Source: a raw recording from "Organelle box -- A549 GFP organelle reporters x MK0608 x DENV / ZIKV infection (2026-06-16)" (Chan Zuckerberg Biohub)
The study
Live A549 human lung adenocarcinoma cells carry one GFP organelle marker and one mCherry virus reporter. Wells combine infection or no infection with MK-0608, an inhibitor of viral genome replication, or its solvent DMSO.

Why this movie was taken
It is one of 16 fields of dengue virus infection with 30 uM MK-0608; uninfected and DMSO wells are the comparisons. Nobody chose it for what it shows, and it may be uneventful. Top left: GFP-TOMM20 (mitochondrial outer membrane). Top right: label-free phase, one plane. Bottom left: mCherry reporter pAL40, a dengue infection sensor. Bottom right: merge, GFP green, mCherry magenta. From general knowledge, not the record: such sensors are anchored in the endoplasmic reticulum and enter the nucleus once cut by the viral protease. Spinning-disk confocal, 0.353 µm per pixel. Only 4 frames, at 0, 6, 12 and 18 h after the first; filming began a few hours after virus was added (dose not given). Cells can move, divide or detach unseen between frames. GFP is a maximum projection that may miss part of the cells' depth. Fluorescence is shown at gamma 0.7 and fixed contrast; bright parts may saturate. Bleaching, drift and focus are uncorrected.

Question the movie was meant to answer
In dengue-exposed cells given MK-0608, do the sensor's location and the mitochondria's shape and arrangement change over 18 h or stay the same, and do cells differ?

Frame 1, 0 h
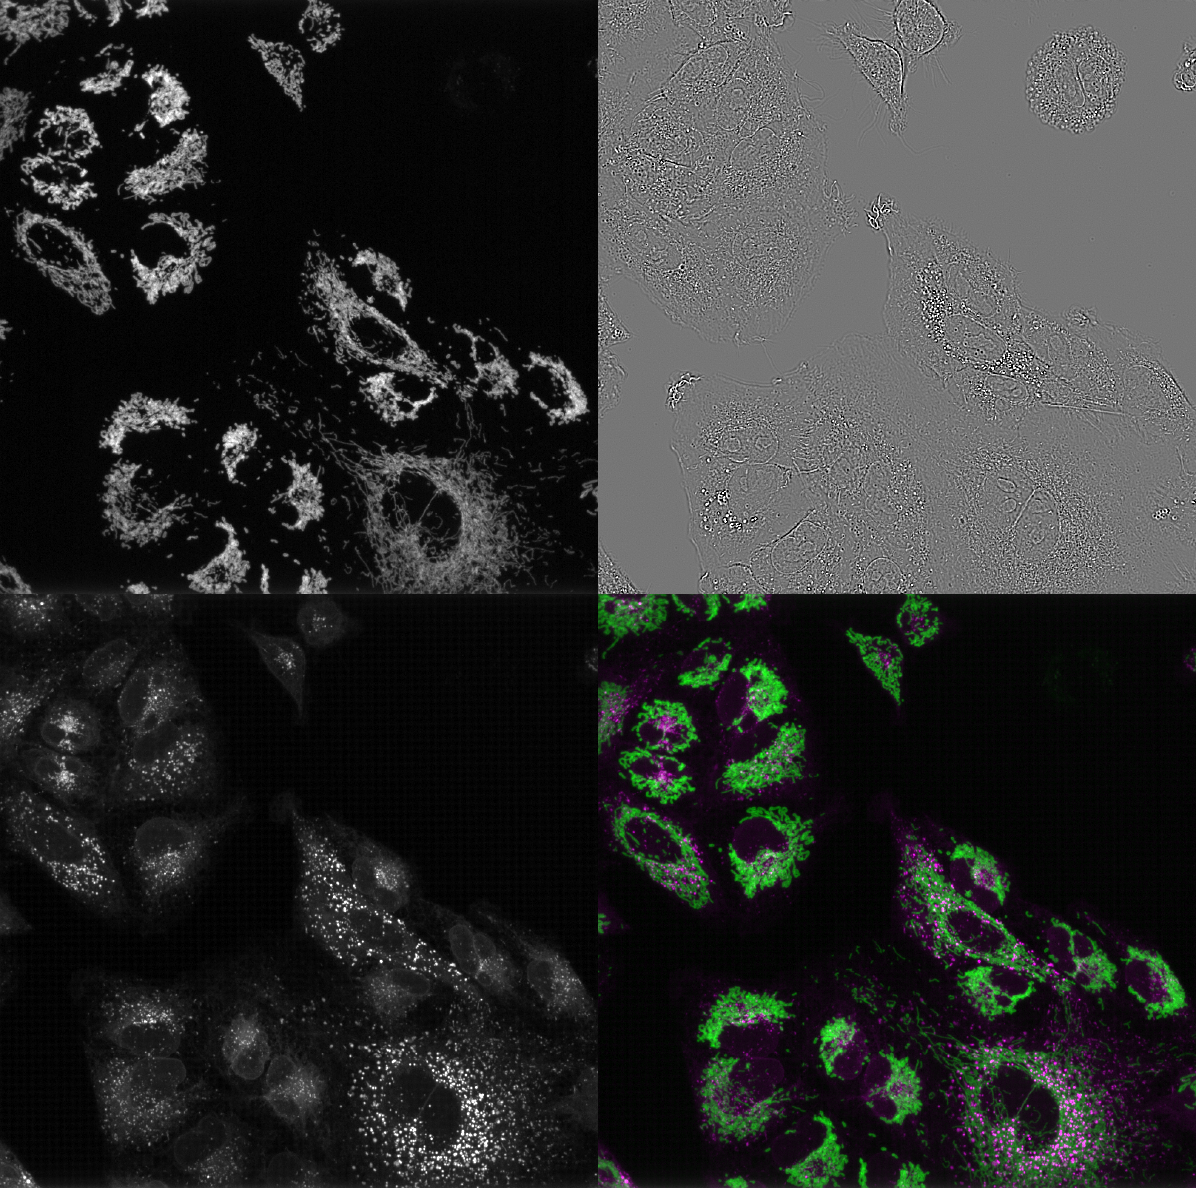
These A549 lung carcinoma cells are a few hours into dengue exposure. Dengue RNA is translated at the ER into a polyprotein, which the viral protease NS2B3 helps cut, and the polymerase NS5 then copies the genome. MK-0608, a nucleoside analogue, should stop that copying, leaving little protease made from incoming RNA alone. The sensor, if ER-anchored as such reporters usually are, should therefore stay out of nuclei. Mitochondria are a second readout: other work reports elongation in dengue infection (PMC13418484), but also fusion loss and shortening as NS2B3 cleaves mitofusins (PMC4696832).

At this point no cell shows clear nuclear accumulation of the sensor. It lies in the cytoplasm, outlines several nuclei, some lobed, as expected for the nuclear envelope, and leaves the paired nuclei of the giant, probably binucleate cell dark; some smaller nuclei carry only faint haze. Its bright puncta, densest in the giant and elongated cells, may be reporter in lysosomes or aggregates and do not by themselves indicate cleavage.

Cells already differ in mitochondria. Most compact cells pack short tubules into crescents beside the nucleus, whereas the giant cell spreads long, thin filaments outward, some crossing its nuclei. This probably reflects cell size and spreading; infection cannot be inferred. One granular cell has almost no signal from either reporter, yet phase shows two smooth, intact nuclear outlines, so it is more likely a poor expresser than dying. Near the sheet's upper edge a rounded cell on retraction fibres disperses its mitochondria, probably around division.

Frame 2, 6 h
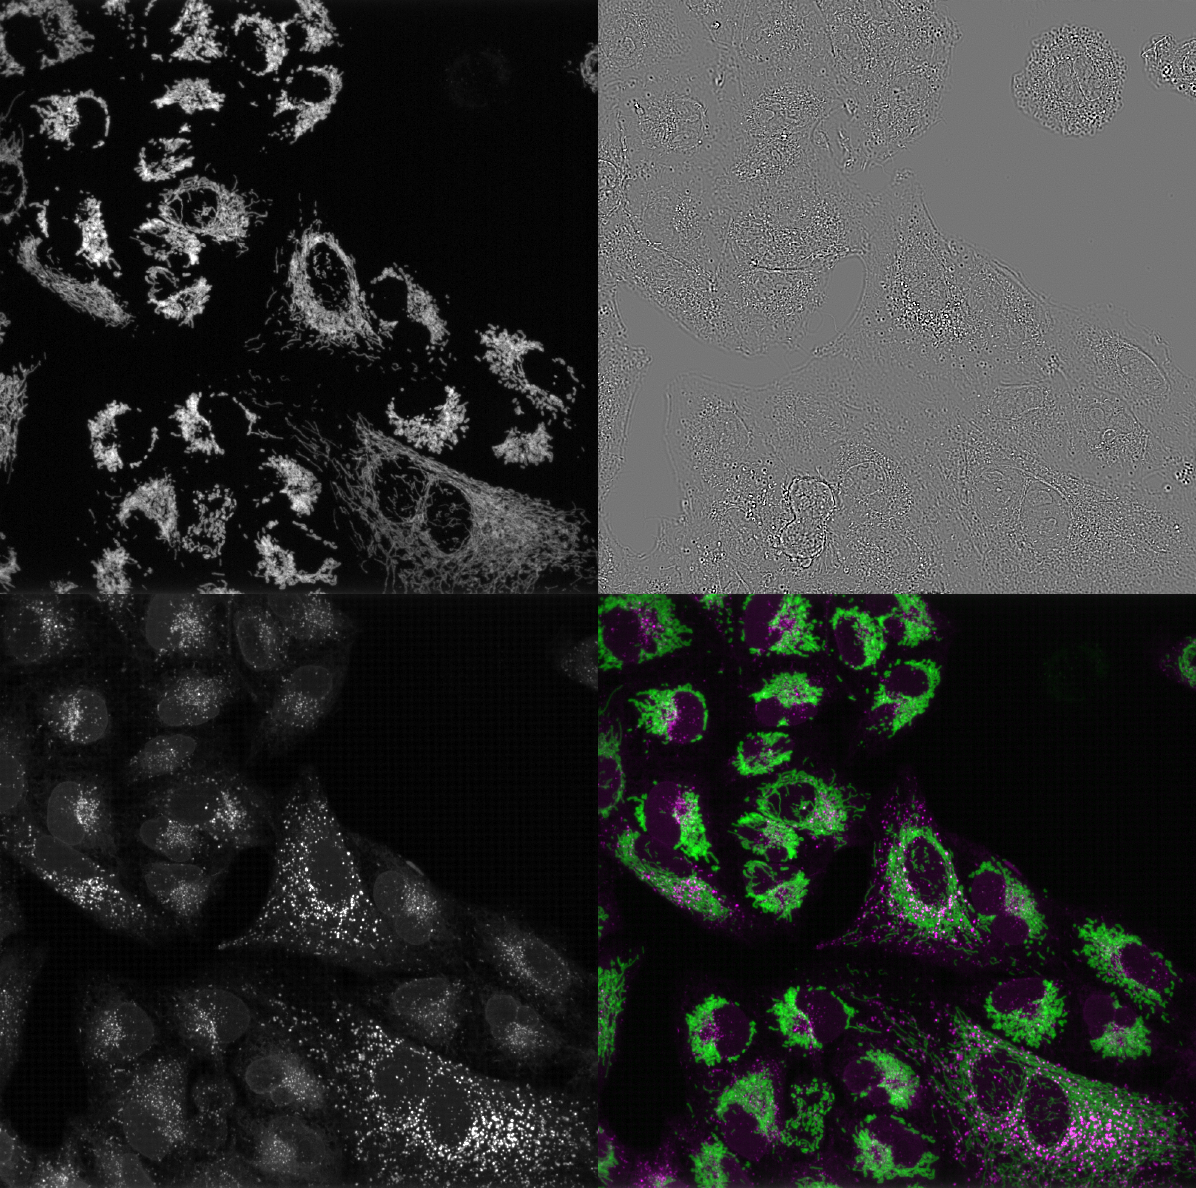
Six hours on, the sensor gives a weak, uneven nuclear signal rather than a clear protease response. Faint haze now fills the nuclei of many compact cells, but most lie in the range that uninfected cells show at this time; only a few, mainly in the upper sheet, stand well above their cytoplasm. The giant and elongated cells keep comparatively dark nuclei and many cytoplasmic puncta, although the giant cell's nuclei have brightened slightly. The clearest nuclei could mark early cleavage by protease from incoming RNA or incomplete inhibition; the general haze needs no virus. A dengue field given only DMSO already has several plainly filled nuclei, so the response here is probably slower.

Mitochondria mostly keep their two arrangements: compact cells hold perinuclear crescents, and the giant cell has drawn its filaments into long parallel arrays around its paired nuclei as it changed shape.

Among the lower compact cells, one is probably completing division: phase shows a sharply outlined two-lobed body with a narrow waist and fibres holding it to the substrate, and both lobes contain short, separated mitochondria. Mitochondria normally shorten for mitosis, so this is not evidence of viral fragmentation. The granular cell persists, still nearly reporter-negative, making rapid death less likely.

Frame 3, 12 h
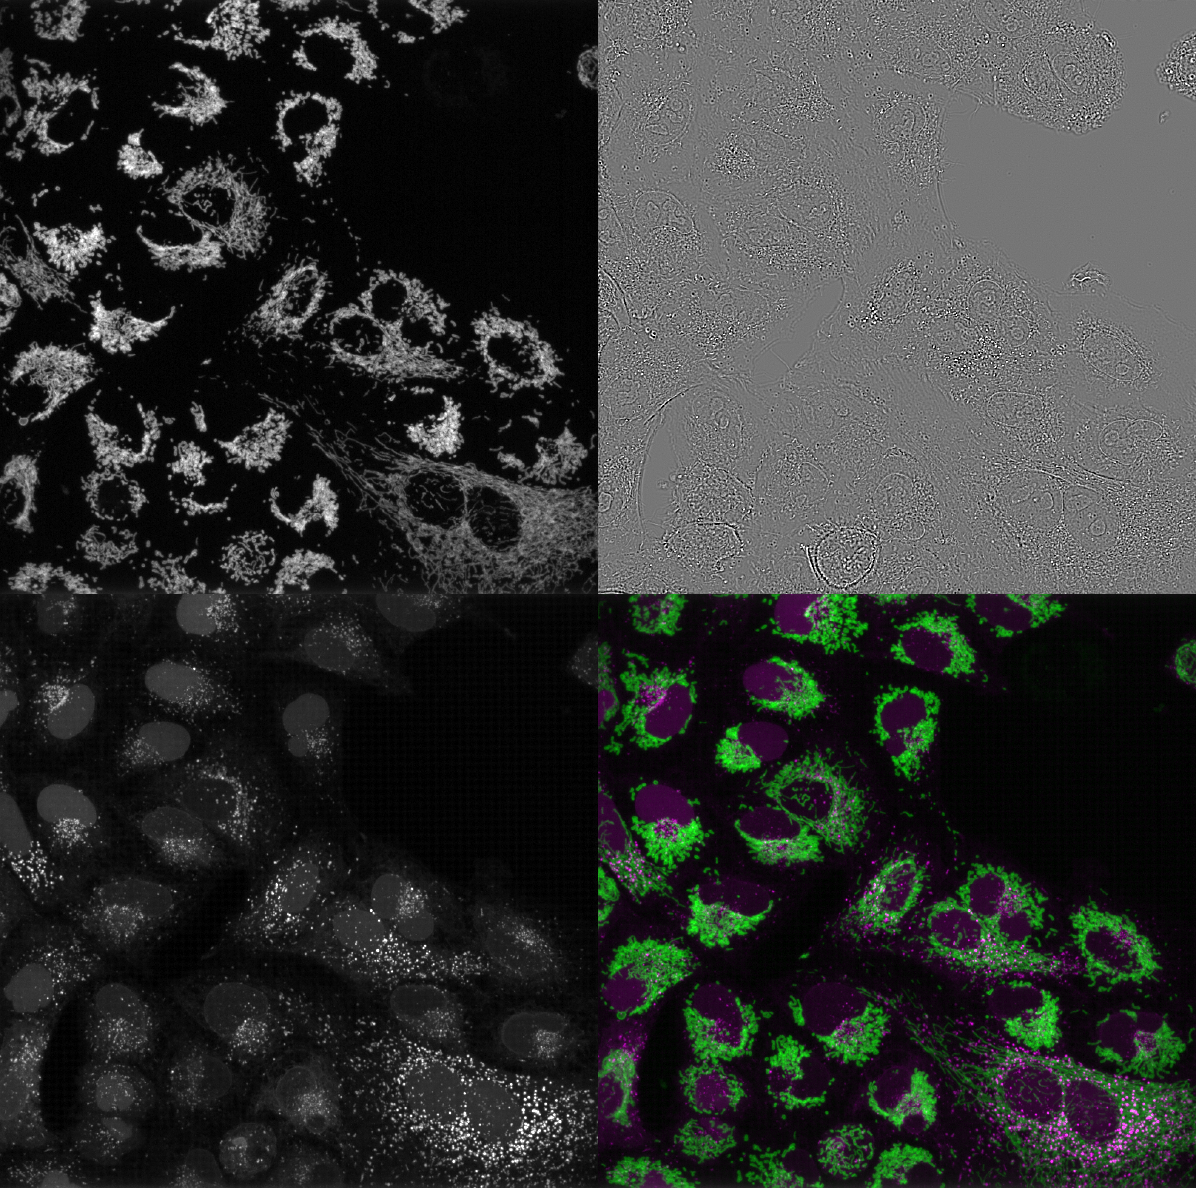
Sensor is building up in nuclei. In many compact cells, especially in the upper sheet, nuclei now stand out smoothly above their cytoplasm, and the giant cell's paired nuclei, previously comparatively dark, have filled to roughly twice their 6 h level. Weaker nuclei elsewhere remain at less than half the upper-sheet level. That pattern favours real redistribution, perhaps slow cleavage by residual viral protease. Uninfected fields with or without MK-0608 show no such smooth filling at 12 h, which argues against background cleavage or a leaky reporter, although it does not prove that replication escaped MK-0608. A dengue field given only DMSO has filled many more nuclei by now, some far more brightly, as expected if the drug slows protease supply.

Mitochondria have not followed: compact cells keep dense crescents and the giant cell keeps long filaments, so there is no field-wide fragmentation or elongation. A rounded, sharply outlined cell in the lower sheet has short mitochondria scattered throughout and diffuse sensor, so it is probably in mitosis. The puncta-rich elongated cell is no longer recognisable; two nearby cells with similar coarse puncta may be its daughters, but no division was seen.

The granular cell has flattened, still shows two nuclei and meets its neighbours while staying almost reporter-negative, so it is probably a viable poor expresser rather than dying.

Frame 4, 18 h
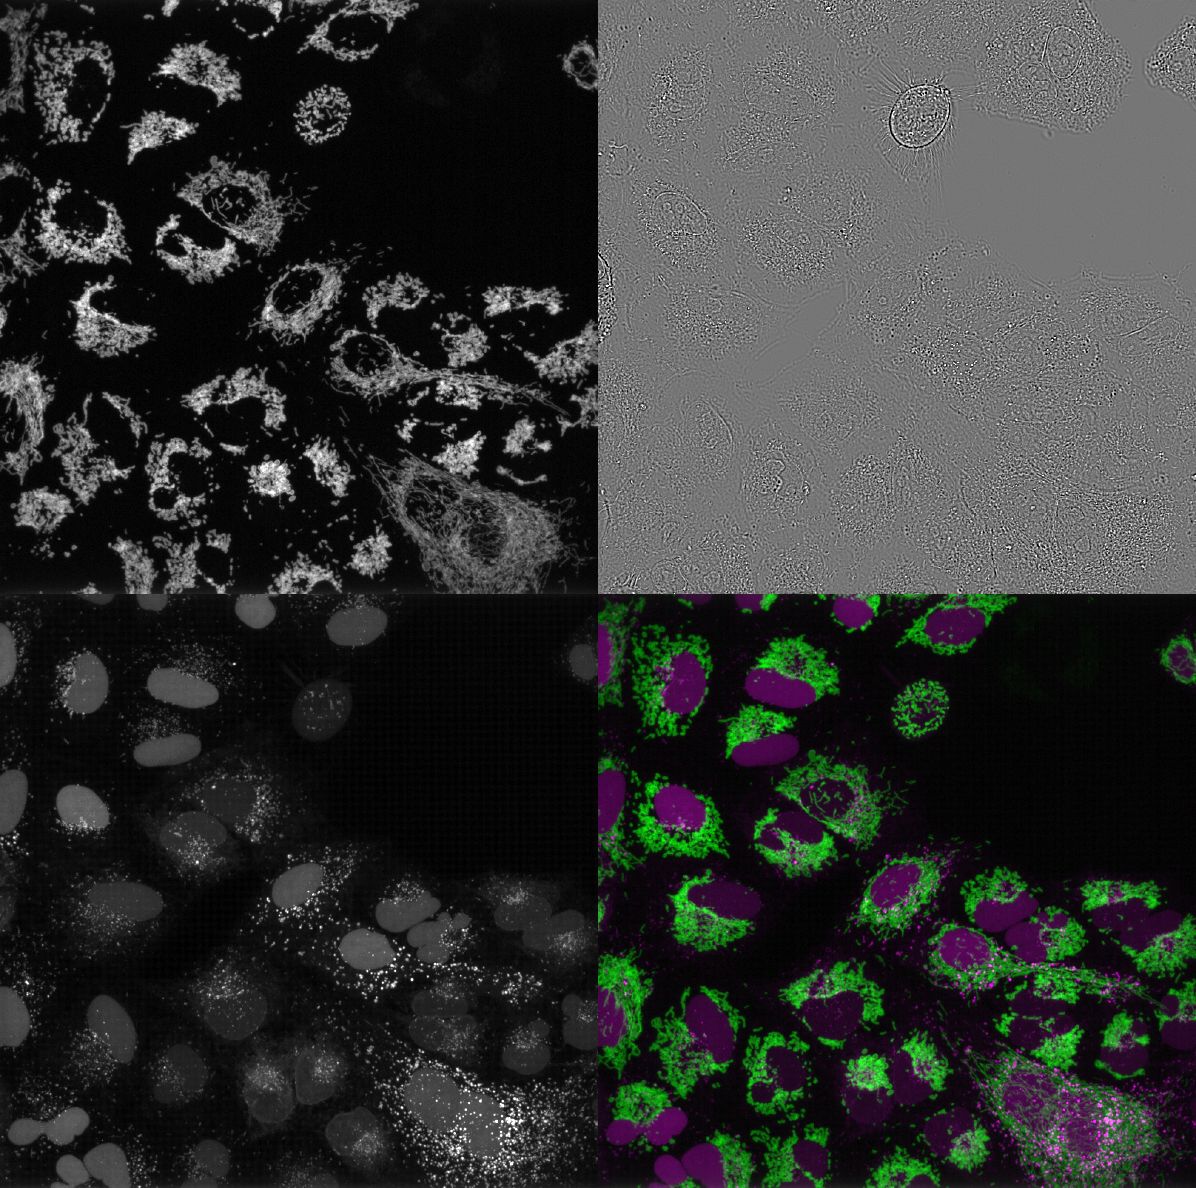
The sensor response now separates cells. In many compact cells, especially in the upper sheet, nuclei are smooth and well above a cytoplasm whose ER haze has dimmed, suggesting that cleaved reporter has left the ER and entered the nucleus. The giant cell's paired nuclei have joined them, about six times brighter than at 0 h. Of the adjacent mid-field pair, one nucleus stays weak and the other is intermediate; several lower cells also stay weak. Uninfected fields, with or without MK-0608, still lack this filling, so infection-dependent proteolysis, probably by NS2B3, is now the best explanation. Almost every cell in a dengue field given DMSO is filled, generally more strongly, which fits a response that MK-0608 slows without abolishing. Reported half-effective doses against dengue are 5-15 µM (PMC4862633), so incomplete inhibition at 30 µM is plausible. Coarse puncta remain outside the nuclei, so that pool is probably not being released.

Mitochondria do not track this split: many strongly and weakly nuclear cells alike hold short tubules beside the nucleus. The giant cell has drawn its long filaments in closer, and an elongated neighbour aligns its mitochondria along a process.

At the sheet's edge, a cell has rounded on retraction fibres, with short mitochondria dispersed and sensor spread throughout: probably mitosis, with its nuclear envelope open, which would let nuclear sensor mix back into the cell. Several nuclei are lobed, but lobed nuclei also occur in uninfected wells and were present here at 0 h, so they are not specifically viral.

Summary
Dengue RNA is translated at the ER into a polyprotein containing the NS2B3 protease, and MK-0608 should block RNA copying and so keep protease scarce. The sensor, probably ER-anchored, should enter nuclei only when cut. At 0 h it lay in cytoplasm and nuclear envelopes, with nuclei dark or faintly hazy. At 6 h weak haze filled many nuclei, mostly no more than in uninfected cells. By 12 h many nuclei exceeded their cytoplasm, and the giant cell's paired nuclei had filled moderately. By 18 h many nuclei, including the giant cell's (about six times their 0 h level), were bright and smooth while others stayed weak. Three uninfected fields never filled this way, so cleavage by viral protease is the best explanation. A dengue field given DMSO filled earlier and more completely.

Mitochondria showed no matching field-wide change. Compact cells kept short perinuclear tubules, whereas the giant cell kept long filaments that it rearranged as it changed shape. More cells occupied the field. A two-lobed cell at 6 h was probably completing division, and rounded cells with dispersed short mitochondria at 12 and 18 h were probably mitotic.

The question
Largely answered. Sensor location changes: nuclei go from mostly dark (0 h) to hazy (6 h), then filled in many cells (12 h) and strongly filled in a subset (18 h). Cells clearly differ, best seen at 18 h. Mitochondrial shape and arrangement stay broadly the same in all four frames, apart from dividing cells and changes that follow cell shape, and they do not track the sensor. Isolated mitochondrial pieces had a median length near 2 µm at every time, as in the comparison fields, but crowded networks could hide a subtle shift. The uninfected fields make the sensor rise infection-dependent. The DMSO field suggests that MK-0608 slows it without abolishing it, but a second MK-0608 field was also extensively filled at 18 h, so one well and few fields cannot give the size of the drug effect. Weak nuclei need not be uninfected, no viral RNA or protein was measured, and six-hour gaps prevent following most cells.

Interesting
1. Neighbours diverge: in an adjacent mid-field pair one nucleus stays weak and the other intermediate at 18 h, while upper-sheet nuclei are two to four times brighter. This could reflect unequal viral entry, drug activation or sensor expression. The difference is clear; its cause is not. Staining for NS3 and viral RNA after imaging, plus a cleavage-resistant sensor, would separate these.

2. Several nuclei appear lobed or clustered at 18 h, including a dumbbell-shaped pair. Lobed nuclei are already outlined at 0 h and occur in uninfected cells, so ordinary A549 instability or faulty division is the simplest reading. I am fairly sure of the shapes, but not of an increase, because filling with sensor makes nuclei easier to see. DNA and lamin labels, filmed every few minutes with and without drug and virus, would test this.

3. Long mitochondrial filaments and abundant coarse sensor puncta occur together in the giant cell and some elongated cells, and also in a large uninfected cell, so the pairing needs no virus. Both could accompany a large, perhaps senescent-like state with more lysosomes. The association is moderately clear but rests on few cells. Lysosome and senescence markers, scored against cell area, would test it.

